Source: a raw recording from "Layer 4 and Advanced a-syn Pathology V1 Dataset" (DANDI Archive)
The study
Alpha-synuclein preformed fibrils, which seed Lewy-like aggregates, were injected into mouse primary visual cortex (V1), and neuronal calcium was imaged there in vivo at 3-6 months (layer 4) or at an advanced stage of pathology.

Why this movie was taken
It is one of many runs collected to follow V1 activity after injection, not chosen for its content. It shows live Scnn1a-Cre:GCaMP8s mouse 1085, 3 months after injection; whether it received fibrils or was a control is not stated. Two-photon imaging of GCaMP8s, mainly in layer 4 excitatory neurons; it brightens when they fire and does not label aggregates. Left: fluorescence, fixed contrast. Right: same field, dF/F above each pixel's 30th percentile in this clip, black 0% to white +67%; decreases are not shown, fine speckle is noise and embossed edges are tissue motion. It is a spontaneous run, with no stimulus times given. Single plane at 10 Hz, 4 raw frames averaged per movie frame (0.4 s); 150 frames, 0-59.6 s, an excerpt (raw frames 1250-1849 of 3000). Frames rigidly aligned and smoothed; bleaching not corrected. Spatial scale not recorded; view may be rotated or mirrored.

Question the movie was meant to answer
What spontaneous activity, if any, do the labelled V1 neurons show during this minute, and where and when?

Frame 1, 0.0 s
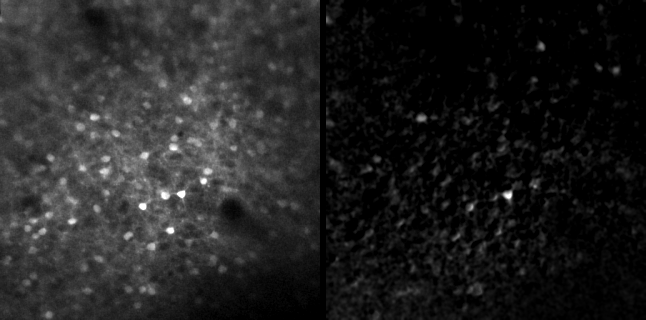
Layer 4 excitatory neurons of mouse V1 are in a sparse, mostly quiet state as this stretch opens. These cells normally receive visual drive from the thalamus, excite one another locally and pass activity mainly to layer 2/3, while inhibitory neurons, which this Cre line should leave largely unlabelled, restrain them. When a neuron fires, calcium enters through voltage-gated channels, binds GCaMP8s and brightens it; the signal outlasts the spikes, so a lit cell has fired now or within roughly the last second.

The labelled somata sit in a hazy mesh of dendrites and axons, with small dark gaps that are probably unlabelled cell bodies, and a larger round void that is probably a blood vessel. Several somata are bright in raw fluorescence, but that may reflect high expression or resting calcium; only the rise over baseline reports activity. By that measure one neuron in the central bright cluster is clearly active, a few scattered cells are weakly raised, and the neuropil shows no coordinated rise.

With no stimulus times given, the run tests what the circuit generates on its own: isolated firing, or shared events driven by arousal or cortical state. Aggregates are unlabelled and treatment is unstated, so this activity cannot yet be tied to pathology.

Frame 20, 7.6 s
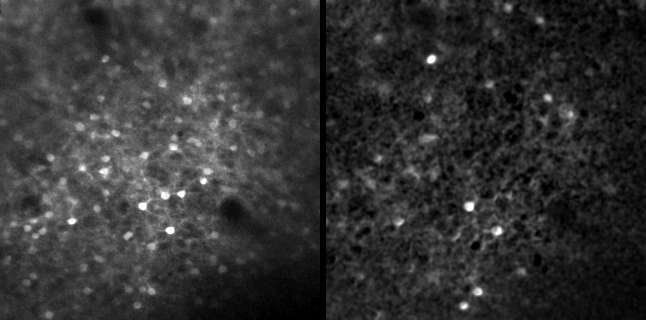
The layer 4 network moves from isolated firing by changing cells toward a broader, partly shared rise, over a neuropil signal that pulses every few seconds. The central neuron active at the start is still raised at 1.2 s, when a nearby cell joins it, but both have fallen back by 2.4 s. Neuropil rises by about 10-12% at 2.0 s and again at 4.8 s with few somata standing out. Between these pulses a cell beside the probable vessel fires at 3.6 s and is still raised at 4.0 s, with another far above the central cluster. That second cell fades, then is bright again by 6.0-6.4 s, suggesting repeated bursts.

Between 6.4 and 7.6 s, two central neurons and two lower ones become strongly raised, with several weaker cells, as neuropil climbs by about 12%. Shared cortical or thalamic input, or arousal, could explain this, with the neuropil reflecting calcium in many dendrites and axons. In V1 layer 2/3, neuropil fluctuations unrelated to the stimulus are coherent over at least 200 µm and far more correlated than cell firing (PMC5519560), which fits a broad pulse that recruits few somata. The cells that look dark against the 7.6 s haze keep their raw brightness, so they are more likely unrecruited than displaced.

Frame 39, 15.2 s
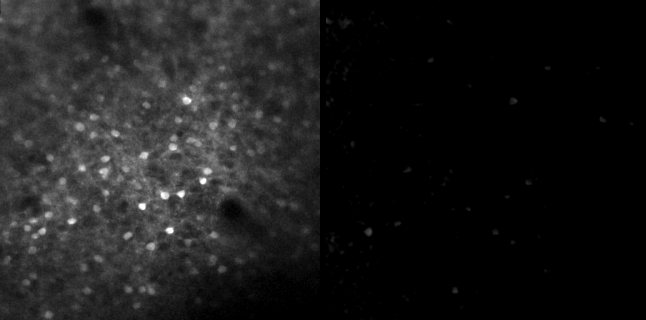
The layer 4 network goes through two more neuropil rises, joined by a largely different set of neurons, and then falls nearly silent. The first event peaks at 8.0 s and has mostly faded by 8.8 s, leaving weak signal in a few of its strongest cells. Neuropil then rises by about 14% at 10.4 s. One neuron at the field's edge stays raised from 10.0 to 12.8 s, suggesting prolonged or repeated spiking, and a cell in the lower group flares at 10.8 s and decays over about 2 s. That cell is a neighbour of the pair active earlier, not one of them.

At 13.6 s neuropil rises again by about 15%, with several neurons above the central cluster by 14.0 s. One lower central neuron fires strongly in this event and in the 7.6 s one, but its earlier partner is only weakly raised and the far upper cell is dark. Shared input probably reaches the whole patch, with each cell's excitability and inhibition deciding who spikes. After a weaker pulse at 14.8 s the rise has gone by 15.2 s while somata remain sharp, which fits calcium clearance after input stops.

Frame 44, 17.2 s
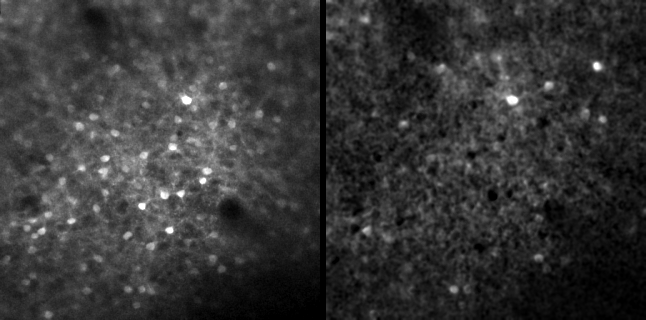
The layer 4 network enters another shared rise, carried mostly by neurons above the central cluster. It starts from the dimmest moment so far, with neuropil at 15.6 s about 18% below its usual level. A strongly labelled upper neuron and a neighbour begin to brighten at 16.0 s. Neuropil recovers at 16.4 s and is raised across much of the patch by 16.8 s, reaching about 14% at 17.2 s. The upper neuron climbs over four frames to a strong peak at 17.2 s, as another cell farther out flares within one frame. Such uneven timing suggests real firing, probably bursts in a few excitable cells on top of broad synaptic input. The central pair stays dark against the neuropil, so these cells are not recruited.

The labelled somata stay in place and keep their sharpness and brightness from 15.2 to 17.2 s, so a depth change is unlikely to make the haze. The pause followed by a broad rise looks more like a swing in shared input, from withdrawal to renewed drive, although nothing here identifies its source.

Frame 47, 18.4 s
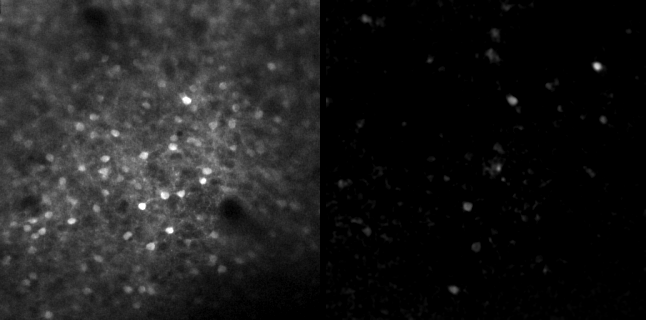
The shared event ends in stages, with the neuropil signal collapsing before the strongest neurons recover. At 17.6 s, neuropil is raised by about 16% across most of the patch, and a neuron beside the dark central pair joins along with a small central spot. By 18.0 s the upper neuropil has faded while the central and lower mesh stays raised, and by 18.4 s nearly all of it is gone. The upper neuron declines from its peak, as expected if spiking has slowed and calcium is being cleared. The outlying cell dims but remains brightest, probably because it fired longer or more strongly. The late central neuron and a lower cell also persist, so recruitment was staggered.

Neuropil drops from about 16% to below baseline within 0.8 s. The somata hardly move or change sharpness, so this is probably loss of shared input rather than a change of plane. Calcium transients are particularly rapid in axons and dendrites, and the jGCaMP8 indicators report them with strong neuropil signals (PMC10060165), so the mesh can clear faster than strongly firing cell bodies. The lasting, cell-specific signals remain the better evidence for spiking; the central pair never visibly joins.

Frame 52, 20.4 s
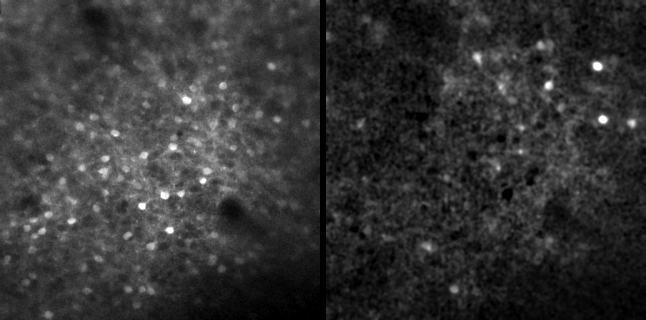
The layer 4 network builds another shared rise, more gradually than the last and led by neurons on the side of the field where the outlying cell lies. That cell dims to about half its usual excess of fluorescence at 18.4 s, then climbs again to roughly double its resting fluorescence by 19.6-20.4 s, implying renewed or repeated spiking rather than slow calcium clearance. A neighbour climbs from weak at 18.4 s to very bright by 19.2 s, another upper cell ramps up from 19.6 to 20.0 s, and a third outlying cell flares at 20.4 s. These somata also brighten in raw fluorescence, supporting real firing.

Meanwhile, the late central neuron fades and the strongly labelled upper neuron holds a moderate plateau, so the strongest activity is passing to different cells. Neuropil rises weakly from 18.8 s and is widespread at about 12% by 20.4 s, strongest above the centre, probably from growing shared input; the tissue is nearly still throughout. Two bright central somata remain at or below baseline, so recruitment is still selective.

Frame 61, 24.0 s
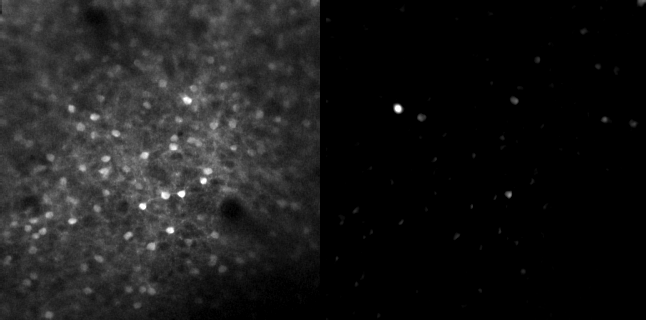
The shared event peaks and breaks up, and firing passes to cells that had been silent. Neuropil is highest at 20.8 s, about 20% above baseline, with only a slight sideways movement. The outlying neurons then decline gradually, while the strongly labelled upper neuron fires again, peaking at 21.6 s.

Two neighbours on the opposite side of the patch are bright from 22.0 s, as the neuropil begins to fall. At 22.8 s one of the two central somata that had stayed dark flares, and its proximal dendrites light up against near-silent neuropil while neighbouring somata look unchanged. That pattern suggests a burst with calcium entering soma and dendrites, perhaps by back-propagating spikes. It weakens to a faint signal by 24.0 s, consistent with a brief burst and clearance.

One of the far-side neurons more than doubles its fluorescence by 22.4 s, peaks at 22.8 s and has lost about two fifths of that rise by 24.0 s. It probably fired a strong train and then slowed, with a signal large enough to remain bright while calcium clears. Neuropil pulses once more, weakly, at 23.2 s and is below baseline at 24.0 s, so shared input has probably lapsed.

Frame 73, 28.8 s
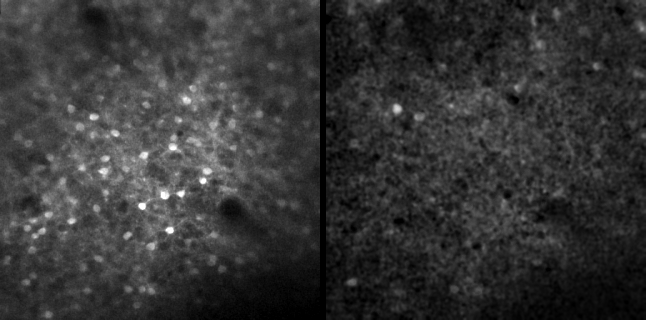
The layer 4 network returns to sparse firing by single cells for about 4 s, then shows an abrupt field-wide neuropil rise at 28.8 s. The long-active far-side neuron drops by 25.6 s but never reaches baseline, so it probably keeps spiking at a lower rate; its neighbour flares at 28.0 s. Elsewhere, a weakly labelled neuron in the centre is raised at 25.6-26.4 s and a cell in the lateral cluster, away from the probable vessel, at 26.4 s. The central soma that burst at 22.8 s is up again at 26.8-27.2 s, having faded in between, suggesting a second, weaker burst. Neuropil pulses only weakly, by about 8% at 25.2 s.

The 28.8 s rise, about 14%, is nearly uniform and at first recruits few somata. The strongly labelled upper neuron and the central soma had already returned to baseline and simply stay there, without dimming in raw fluorescence. The tissue does not move measurably and somata stay sharp, so a broad wave of synaptic and axonal calcium is the likelier source. In V1, arousal is known to depolarise cells before hyperpolarising them (PMC5883328) and might supply such drive, but behaviour was not recorded here.

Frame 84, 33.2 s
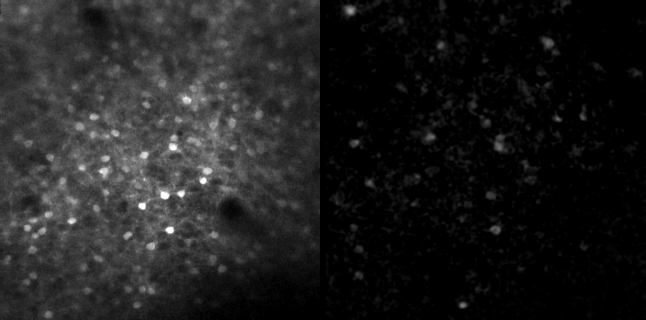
The layer 4 network carries the neuropil rise onward for more than a second, and several central neurons join it before single cells take over. At 29.2 s neuropil is about 16-17% above baseline and a few bright central somata rise by 25-45%, well beyond the mesh around them; the soma that burst earlier follows, peaking at 30.0 s. The strongest response then comes from a neuron at the lower edge of the field. It more than doubles its fluorescence by 30.4-30.8 s, stays high at 31.2 s, then fades to weak by 33.2 s, as expected from a burst followed by calcium clearance. A far-corner neuron is bright from 31.2 to 33.2 s, suggesting longer or repeated firing, while an upper neuron flares briefly at 32.0-32.4 s. The far-side neurons finally return to near baseline.

Neuropil falls by 31.6 s, returns at 32.0-32.8 s at about 13-16% and is gone again at 33.2 s. Embossed edges at 31.6-32.0 s show the tissue sliding sideways by a small fraction of a cell body, which blurs weak somatic signals. The silent somata keep their brightness throughout, so a depth shift is not needed to explain the haze; repeated shared input is more likely.

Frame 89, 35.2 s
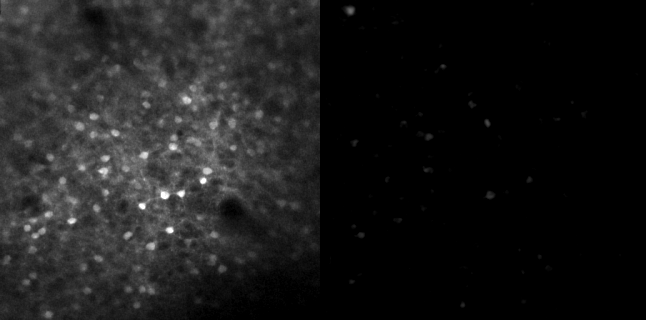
The layer 4 network falls back to weak, sparse firing, and no new shared event is established. The far-corner neuron fades gradually but remains the brightest at 35.2 s, as expected if its spiking slows or stops and calcium is cleared. A neuron above and to one side of the centre stays raised from 33.2 to 34.8 s, strongest around 34.0-34.4 s, implying prolonged or repeated spiking. Another upper central neuron rises at 34.0 s, is clearest at 34.8 s and has weakened by 35.2 s.

Adjacent central somata rise modestly at 34.0-34.4 s. Their signal outlasts the haze at 34.4 s, which favours brief firing, and they are back near baseline at 34.8 s.

Neuropil flickers by only about 3-4% above baseline at 33.6-34.0 s and 34.8 s, falling below it at 34.4 s and by about 10% at 35.2 s. The tissue is nearly still and the somata keep their sharpness, so this switching is probably small, brief swings in shared input rather than movement in depth. Few cells spike with it.

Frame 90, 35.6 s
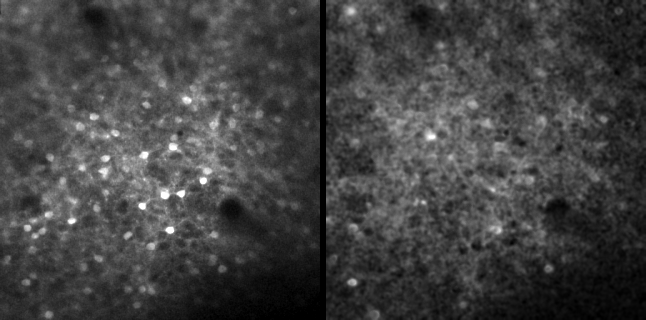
The layer 4 neuropil jumps across almost the whole patch within 0.4 s, from about 10% below its usual level to about 20% above it, and many somata rise with it. Field-wide synaptic input, perhaps linked to arousal, could raise calcium in many dendrites and axons at once while driving most cells only weakly. The labelled somata stay sharp and in place in raw fluorescence, and none dims, so this is probably a real calcium rise rather than a change of plane. A thin process now visible near the central cluster has therefore probably filled with calcium.

The upper central neuron, weakly raised at 35.2 s, is now strongly raised, and a lower central neuron rises from baseline to about 40%. Several other bright central somata rise by 30-40%, and the brightest somata as a group rise slightly more than the neuropil around them. Because the surrounding mesh adds little to such bright cells, these are probably their own responses. Recruitment is thus broad but mostly modest, with only a few neurons firing strongly.

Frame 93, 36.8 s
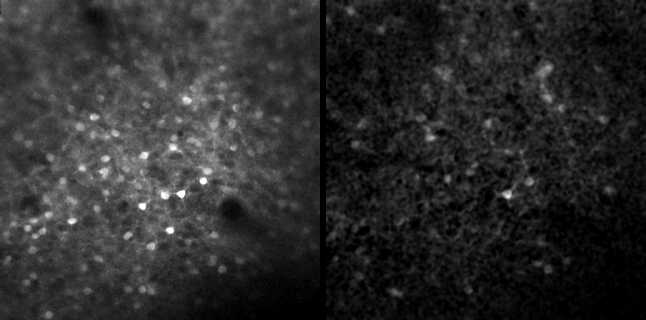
The layer 4 network stays in the diffuse neuropil rise for about 1 s before it subsides, and firing passes from the upper central neuron to other cells. That neuron stays strongly raised at 36.0 s, then declines to a moderate signal by 36.8 s, as expected after a burst while calcium is cleared. A small central neuron peaks at 36.4 s and weakens within one frame.

At 36.8 s one of the bright central pair flares together with its proximal dendrites, while its partner stays dark. It is probably the neuron that burst this way at 22.8 s; soma and dendrites filling together again, with the cells beside it unchanged, suggest spikes propagating back into the dendrites. A string of upper neurons rises weakly too.

Neuropil eases at 36.0 s, recovers to about 20% at 36.4 s and falls to about 8% at 36.8 s. The somata neither shift nor change sharpness, so this is probably shared input waning. The thin process seen at 35.6 s is nearly gone by 36.0 s, as a brief calcium transient in a dendrite or axon would be.

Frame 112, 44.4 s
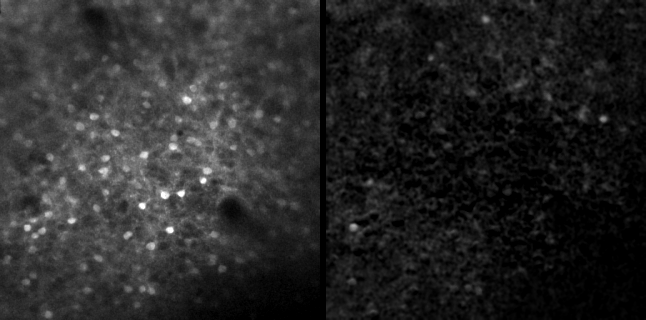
The layer 4 network combines sparse firing by scattered neurons with one broad neuropil rise. The upper string fires longer than its weak start suggested: one cell is strong at 38.0 s, then faint by 39.2 s, when a central neuron that fired at 38.8 s stands out in an otherwise nearly silent field.

A cell in the lateral cluster away from the probable vessel is raised from 38.8 s, peaks near 40.8 s, brightens again at 44.0 s and is still raised at 44.4 s. It also brightens in raw fluorescence, supporting prolonged or repeated spiking. A neighbour flares at 40.4 s and fades, as does a central neuron at 40.0-40.4 s. The central soma that burst at 36.8 s is moderately raised again at 40.0-43.2 s, without the same dendritic signal, probably from fewer spikes. Two upper neurons are bright at 42.4-43.2 s but weak by 44.4 s, consistent with calcium clearance. On the vessel side, above the vessel, an outlying neuron active near 20 s fires again, peaking at 43.6 s.

Neuropil peaks at about 19% at 40.4 s and is nearly gone by 42.0 s. The tissue is still and somata stay sharp, so shared input that makes only a few cells fire strongly is the likelier cause.

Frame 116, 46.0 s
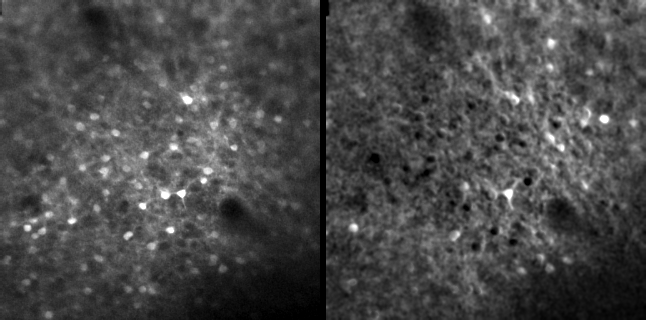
The layer 4 network falls nearly silent, then firing builds in a local group of neurons before an abrupt field-wide neuropil rise. At 44.8-45.2 s little is raised apart from a few cells; the long-active lateral neuron strengthens at 45.2 s and stays bright through 46.0 s, implying renewed or continued spiking. On the vessel side, above the vessel, the group that fired at 43.6 s rises weakly at 45.2 s. By 45.6 s its outlying neuron reaches the top of the scale with nearby neuropil and an upper neuron, probably from local excitation or shared input.

At 46.0 s neuropil jumps to about 24%, covering most of the patch. Crescent-shaped edges show that the tissue also slides sideways by a small fraction of a cell body, yet the silent somata keep nearly all their brightness. Shared input therefore probably dominates the haze, with movement distorting its detail; arousal could produce both, after the local firing.

A soma in the bright central pair lights up with its dendrites, as at 22.8 and 36.8 s. The cells beside it look nearly unchanged in raw fluorescence, so a burst filling soma and dendrites is more likely than a focus change.

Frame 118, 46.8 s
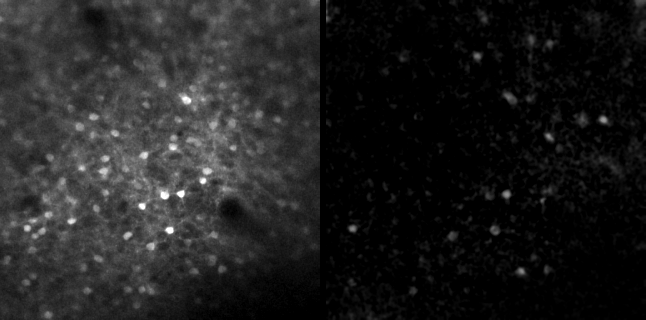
The layer 4 network drops out of the field-wide neuropil rise within 0.8 s, leaving a scattered set of neurons with decaying signal. The haze weakens to about 14% at 46.4 s amid embossed edges and is at baseline by 46.8 s as the tissue settles. The silent somata barely change in brightness across the drop, so it is probably a real fall in calcium, with sideways movement only distorting its detail. Only a trace of neuropil remains on the vessel side, where firing had begun.

The most active vessel-side neuron loses more than half its signal over the 0.8 s, and an elongated neighbour and the strongly labelled upper neuron also fade but stay raised, as expected from spiking followed by calcium clearance. A cell farther up stands out only from 46.4 s, suggesting later recruitment. The soma in the central pair also remains moderately raised after its dendrites and thin process fade, as a burst would leave it, because thin dendrites usually clear calcium faster than the cell body.

A lower central soma shows a weak, ring-like rise. GCaMP usually stays out of the nucleus, so a faint ring fits a small calcium rise in the cytoplasm, though slight residual movement could contribute.

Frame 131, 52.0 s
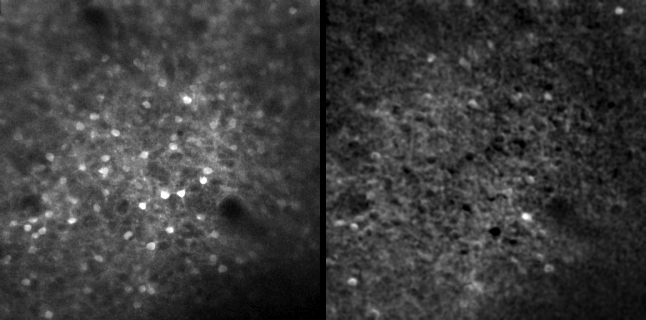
The layer 4 network alternates between near silence and short events, the largest a regional one that starts on the vessel side, well above the vessel. At 47.6 s the partner in the central pair is moderately raised, with a hint of a thin process. At 48.0 s the neuron that burst at 46.0 s lights up again with its dendrites, so both cells of the pair probably fire within a second.

Weak neuropil at 48.4 s strengthens regionally by 49.6 s, as one neuron there, the cell that was strong in the upper string at 38.0 s, nears the top of the scale. At 50.0 s neuropil is raised by about 11% over much of the patch, that neuron stays bright and a small central neuron flares. The haze is gone by 50.4 s, while the upper neuron fades through 51.6 s. This fits a burst within shared input, then calcium clearance. A cell in the far corner on this side weakens, then strengthens again by 51.6 s, suggesting renewed spiking.

At 52.0 s neuropil rises almost everywhere, by about 17%. A few central somata stay at baseline and look dark against it, but they lose little light, so unrecruited cells in a broad input are likelier than a depth shift. A neuron beside the vessel, just detectable at 51.2 s, flares.

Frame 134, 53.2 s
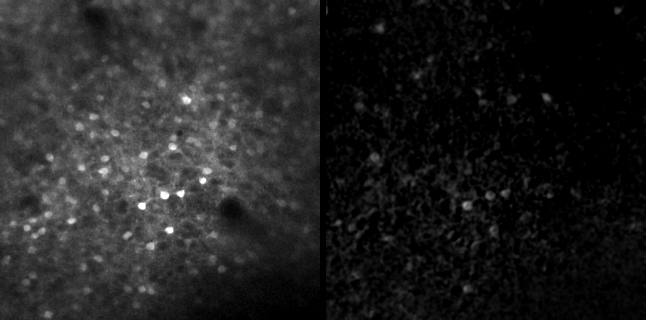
The layer 4 network comes out of the field-wide neuropil rise over 1.2 s, leaving mostly decaying single-cell signals. Neuropil weakens at 52.4 s, clears first from the upper vessel side by 52.8 s, then almost vanishes at 53.2 s. Crescent-shaped soma edges at 52.8 s show the tissue sliding sideways by a small fraction of a cell body. The silent somata lose little brightness, so fading shared input probably explains most of the fall, with movement obscuring detail.

The neuron beside the vessel falls from its flare to moderate at 52.4 s and continues down to weak by 53.2 s, as expected after a brief burst. The far-corner cell also fades. A lateral neuron is brightest at 52.4-52.8 s and weaker at 53.2 s, suggesting it fired later. A lower central neuron also rises at 52.8 s and is weak again at 53.2 s.

At 53.2 s the central pair and a neighbouring soma are raised together, weakly in the pair. One of the pair is fading from a stronger signal at 52.0-52.4 s, so it probably fired earlier. The neighbour has climbed in steps from near baseline at 52.0 s, which fits weak spiking, though sideways movement between these frames makes so small a change uncertain.

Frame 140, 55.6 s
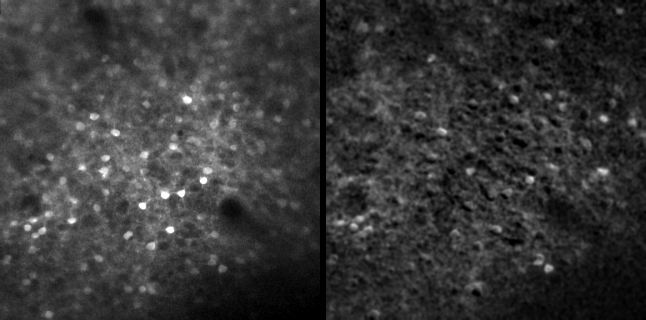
The layer 4 network fires in a small central group, then passes activity outward to the vessel side and the lateral cluster as neuropil rises. At 53.6 s both central-pair neurons and the soma next to them are raised by about 30% above nearly silent neuropil, with a thin process joining the pair. One of the pair and the adjacent soma halve by 54.0 s, while the other stays raised for longer. This uneven growth and decay makes brief firing more likely than movement.

From 54.8 s, neurons and nearby neuropil become raised on the vessel side, above the vessel, where firing also built up at 45.6 s; the same outlying neuron takes part. A lower central neuron fires at 54.8-55.2 s. Lateral cells and an upper neuron persist from 54.8 to 55.6 s, favouring real spiking, and a neuron below the vessel is bright by 55.6 s.

Neuropil grows from about 6% to 14% over about 1 s, as shared input might produce. Embossed soma edges show small sideways movement, but the silent somata keep their brightness. The central pair is now only slightly above the surrounding neuropil and others stay dark, so recruitment remains selective.

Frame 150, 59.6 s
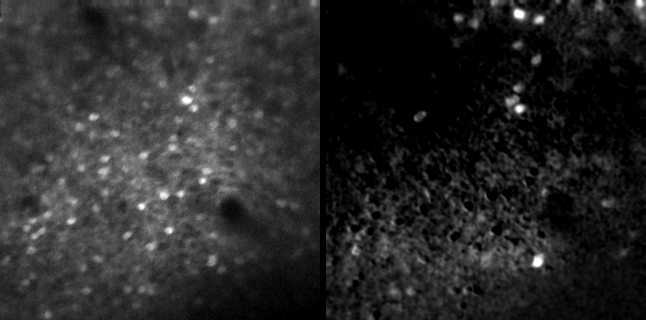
The layer 4 network quietens, then ends the excerpt in a sustained shared rise, during the strongest sign of tissue movement. The preceding event has largely faded by 56.4 s. An upper neuron on the side away from the vessel strengthens at 56.8 s, before the haze, and stays strongly raised through 58.8 s, so sustained firing is likely.

Neuropil jumps to about 21% at 57.2 s and peaks near 23% at 57.6 s, when the strongly labelled upper neuron and several vessel-side cells flare. From 57.6 s many central somata lose light and the arrangement of bright cell bodies changes, so here the plane really is moving in depth. The vessel-side cells mostly vanish by 58.4 s, as somata begin to appear at the upper edge. The strongly labelled neuron dips, then brightens again beside a new neighbour at 58.8 s, when a cell below the vessel also flares; firing and displacement cannot be separated for these late cells.

At 59.6 s the upper neuropil is lost while the lower stays raised, and more somata have lost light; uneven depth displacement probably explains both. Arousal could drive both movement and firing. Overall, the minute shows selective, shifting firing over recurrent shared neuropil rises, which only at this point are badly entangled with movement in depth.

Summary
Layer 4 excitatory neurons of V1 receive thalamic drive, excite one another locally and are restrained by inhibition; GCaMP8s reports the calcium that enters when they fire. During this minute two kinds of activity overlap. Single neurons fire sparsely, in changing combinations, while the neuropil pulses field-wide every few seconds, typically by 10-24%. These pulses run through the whole minute, including 2.0, 4.8, 8.0, 10.4, 13.6, 17.6, 20.8, 29.2, 35.6, 40.4, 46.0, 52.0 and 55.6 s, and each recruits a different small set of neurons. Outlying vessel-side neurons lead the 20.4 s event while a central neuron active at 0.0 s is dark; at 35.6 s many central somata rise modestly together. Until about 57 s the somata stay in one plane, sliding sideways only slightly, so the pulses are probably real calcium in dendrites and axons. From 57.6 s many somata lose light as others appear, and movement in depth confounds the last event. Near silence returns between pulses, deepest at 15.6 s.

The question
The movie largely answers this. Neurons clearly fire without any indicated stimulus: the central neuron at 0.0 s, outlying cells at 20.4 s, a far-side cell at 22.4 s, a lower-edge cell at 30.4 s and an upper cell at 56.8-58.8 s. Firing is sparse, shifts between cells, and lasts from under a second to several seconds. The network also shows synchronous neuropil rises across the field, in keeping with the widespread neuropil coherence reported in V1 layer 2/3 (PMC5519560). Two other recordings from this mouse, one of them with visual stimulation, fluctuate by a similar amount. Their source, whether thalamic, cortical or arousal-linked, is not reported here. One minute, with unknown treatment and unlabelled aggregates, cannot show whether pathology alters this activity.

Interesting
1. One neuron of the central pair brightens together with its dendrites at 22.8, 36.8, 46.0 and 48.0 s, while neighbouring cells look nearly unchanged. This could be bursting with back-propagating spikes or dendritic calcium events. Confidence is fairly high for the joint rise, moderate for its cause. Fast soma-dendrite imaging with a calcium-insensitive red marker, or voltage imaging, would test it.

2. The same outlying vessel-side neuron fires strongly around 19-23 s and again at 43.6, 45.6-46.4 and 54.8-57.6 s, and a neighbour joins in at 20.4, 43.2, 46.0 and 55.6 s. At 45.6 s this firing precedes the wider neuropil rise. The cells may form a connected or co-driven subgroup. Confidence is moderate that they recur together and low that they lead. Longer recordings with pupil and locomotion tracking and shuffled correlations would help.

3. Some neurons stay bright for seconds, such as an outlying cell at 17-23 s, a far-side cell from 22 s and a lateral cell from 39 to 46 s. Renewed rises within these periods point to repeated firing; slow clearance may add to it. Pathology-related hyperexcitability is speculative: increased spontaneous activity and synchrony were found in layer 2/3 of somatosensory cortex nine months after fibril injection (PMC8643497), but treatment here is unknown. Targeted electrophysiology and matched phospho-synuclein staining in fibril and control mice would distinguish these.

